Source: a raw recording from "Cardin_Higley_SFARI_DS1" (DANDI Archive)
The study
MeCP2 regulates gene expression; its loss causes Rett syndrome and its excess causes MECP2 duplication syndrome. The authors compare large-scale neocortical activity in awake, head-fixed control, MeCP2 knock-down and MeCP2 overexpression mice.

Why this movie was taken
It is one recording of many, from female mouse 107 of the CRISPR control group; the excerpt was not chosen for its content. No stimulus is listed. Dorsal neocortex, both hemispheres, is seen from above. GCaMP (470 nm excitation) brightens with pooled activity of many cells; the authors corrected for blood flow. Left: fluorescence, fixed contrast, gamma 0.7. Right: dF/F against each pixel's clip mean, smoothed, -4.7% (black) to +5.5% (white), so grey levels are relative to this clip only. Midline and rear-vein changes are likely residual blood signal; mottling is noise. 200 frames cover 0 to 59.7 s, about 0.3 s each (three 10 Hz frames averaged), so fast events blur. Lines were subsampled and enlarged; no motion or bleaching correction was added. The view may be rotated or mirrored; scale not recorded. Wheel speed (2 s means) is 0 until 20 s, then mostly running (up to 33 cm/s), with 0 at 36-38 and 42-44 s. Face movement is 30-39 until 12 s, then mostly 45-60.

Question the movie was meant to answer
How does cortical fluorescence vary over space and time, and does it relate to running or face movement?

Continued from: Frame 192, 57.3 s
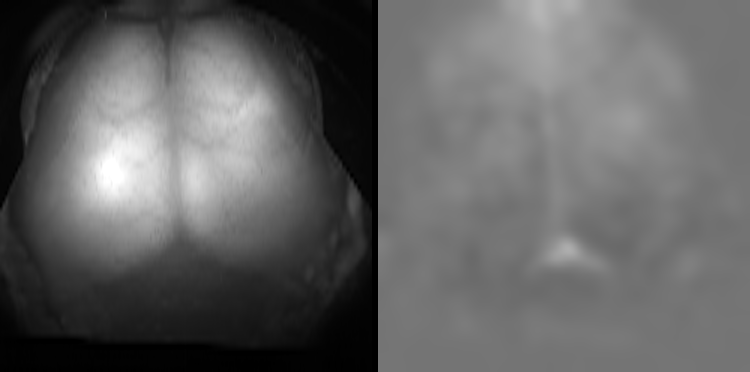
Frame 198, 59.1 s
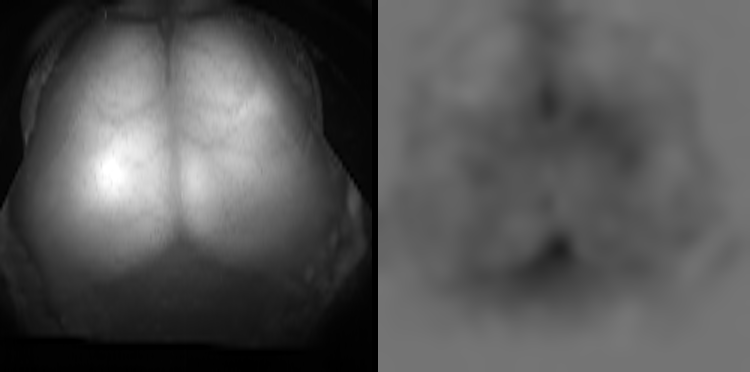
The cortex shows a fast venous swing followed by a slower fall in central areas. The rear vein junction saturates at 57.9 s, with only a modest rise across both hemispheres, then passes through neutral to near the bottom of the scale by 58.8 s. Blood leaving and refilling the sinuses, or brain movement, probably drives most of this, because so rapid a reversal centred on veins does not fit GCaMP.

By 59.1 s the rear junction is already recovering, yet central cortex has fallen further, deepest in an arc in one hemisphere with a weaker counterpart opposite. Frontal and lateral cortex stay closer to average. This mismatch could reflect falling sensorimotor firing and slow GCaMP decay, or a delayed change in cortical vessels.

The wheel has not stopped but averages only 4 cm/s, far below the 15 to 33 cm/s of the earlier bursts, so the low central signal again accompanies slow movement. In this mouse, central cortex tends to be high when running is fast and low when it is slow or absent, with exceptions such as the fade at 27.0 s. Residual blood follows the same course, which limits that reading.

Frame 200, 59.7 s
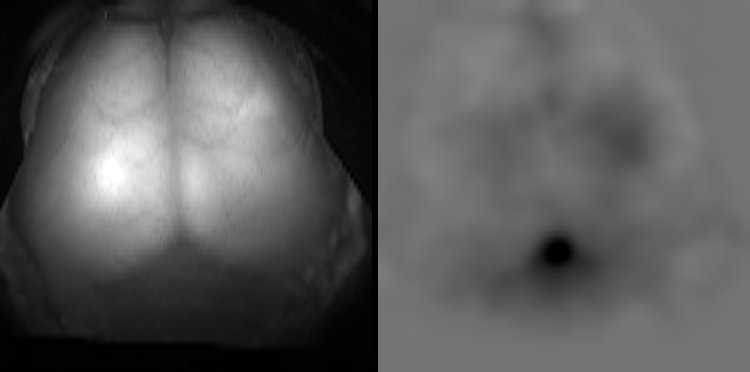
The cortex ends the excerpt recovering around a pair of low central patches while the rear veins fall again. By 59.4 s most of both hemispheres has risen toward the clip average, and by 59.7 s the frontal and lateral margins are at or slightly above it. Over that last 0.3 s the rear vein junction drops to the bottom of the scale, so its recovery at 59.1 s was only brief. The anterior midline partly clears meanwhile, so these vessels again do not act as one blood signal.

Most of the cortical rise comes while the rear junction is steady or falling, so sinus emptying there cannot explain the recovery; returning firing or constricting cortical vessels could. The patches are deeper in one hemisphere, where the earlier arc has become more compact, and resemble those of opening rest. They probably reflect lower sensorimotor firing, although local vessel dilation remains possible. The wheel is close to stopping, at 4 cm/s on average, so this low state fits reduced limb movement even though no full pause is listed.

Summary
The dorsal cortex of this awake control mouse reports pooled neuronal calcium through GCaMP, overlaid by residual signal from the large veins. At rest (0-20 s) both hemispheres fluctuated without running. Shared dips at 2.1, 8.4, 11.4 and 18.6 s were steepest over the midline sinus and rear veins, so blood probably dominated them, while paired central patches, probably sensorimotor, often sat lower than their surroundings and the lateral margins rose briefly on their own (7.2, 17.7 s). Around running onset (20.7-21.6 s) nearly all cortex rose and paired wings spread across central cortex. The shared part receded by 21.9 s, but central patches stayed 2.4 to 5% high until 25.8 s, then faded to near average by 27.0 s during fast running. The patches were low around the pauses (37.2, 44.1 s) and filled in as running returned (38.4, 44.7 s), with further bursts at 45.6 and 48.6-48.9 s. Posterior cortex rose separately at 54.0 s. Central cortex was low again at 56.1 and 59.7 s as the mouse slowed. Limb motor commands, sensory feedback and arousal probably drive the regional part.

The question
The movie answers this partly. Cortical fluorescence varies as a shared, vein-linked swing plus a more regional, bilateral central pattern. Both follow running. In 2 s means, cortical level correlates with wheel speed (r about 0.8), central patches most and lateral cortex least. After 20 s, central patches average about 2% above the clip mean at 10 cm/s or faster and slightly below it when slower. The lows at 33.3, 56.1 and 59.7 s came with or close to slowing; the clearest exception is the fade at 27.0 s at 28 cm/s. Face movement shows little relation at rest, when its increase after 12 s preceded further dips (14.1, 18.6 s), but tracks cortex once running begins (r about 0.75), when the two behaviours change together. The veins follow running just as closely and account for about 86% of the cortical variance; what remains of the cortical average does not follow speed. Residual blood, 2 s wheel averages and three starts in one animal prevent a firm or causal link.

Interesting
First, the paired central patches stand below their surroundings at rest and in pauses, even when the rear veins are nearly neutral (37.2, 44.1 s). Part of this is the reference: these areas rise most during running, which fills two thirds of the clip, so rest must fall below their mean. In another session of this mouse, mostly at rest, they match their surroundings before running, exceed them during it and dip below afterwards. They probably mark limb sensorimotor cortex engaged by running. Limb-area mapping, electrical recording and a calcium-insensitive fluorophore would test this.

Second, the rear veins brighten within 0.3 s near running starts (21.0, 38.1, 44.4 s). All cortex starts to rise in the same step and the central patches go on rising in the next, so no firm order separates them; at 48.3 s the patches rise first. Bracing or breathing might empty the sinuses. Sideways brain movement is too small to make these swings, but movement in depth could. Full-rate reflectance imaging and respiration and muscle recordings would help.

Third, the central response fades within seconds of the first onset and comes back in bursts during running (45.6, 48.6 s), and posterior cortex rises at 54.0 s while the rear veins drop. Adaptation, speed changes or arousal could explain this; confidence is low for the cause. Aligning many bouts to full-rate wheel speed, paw video and pupil size would distinguish them.

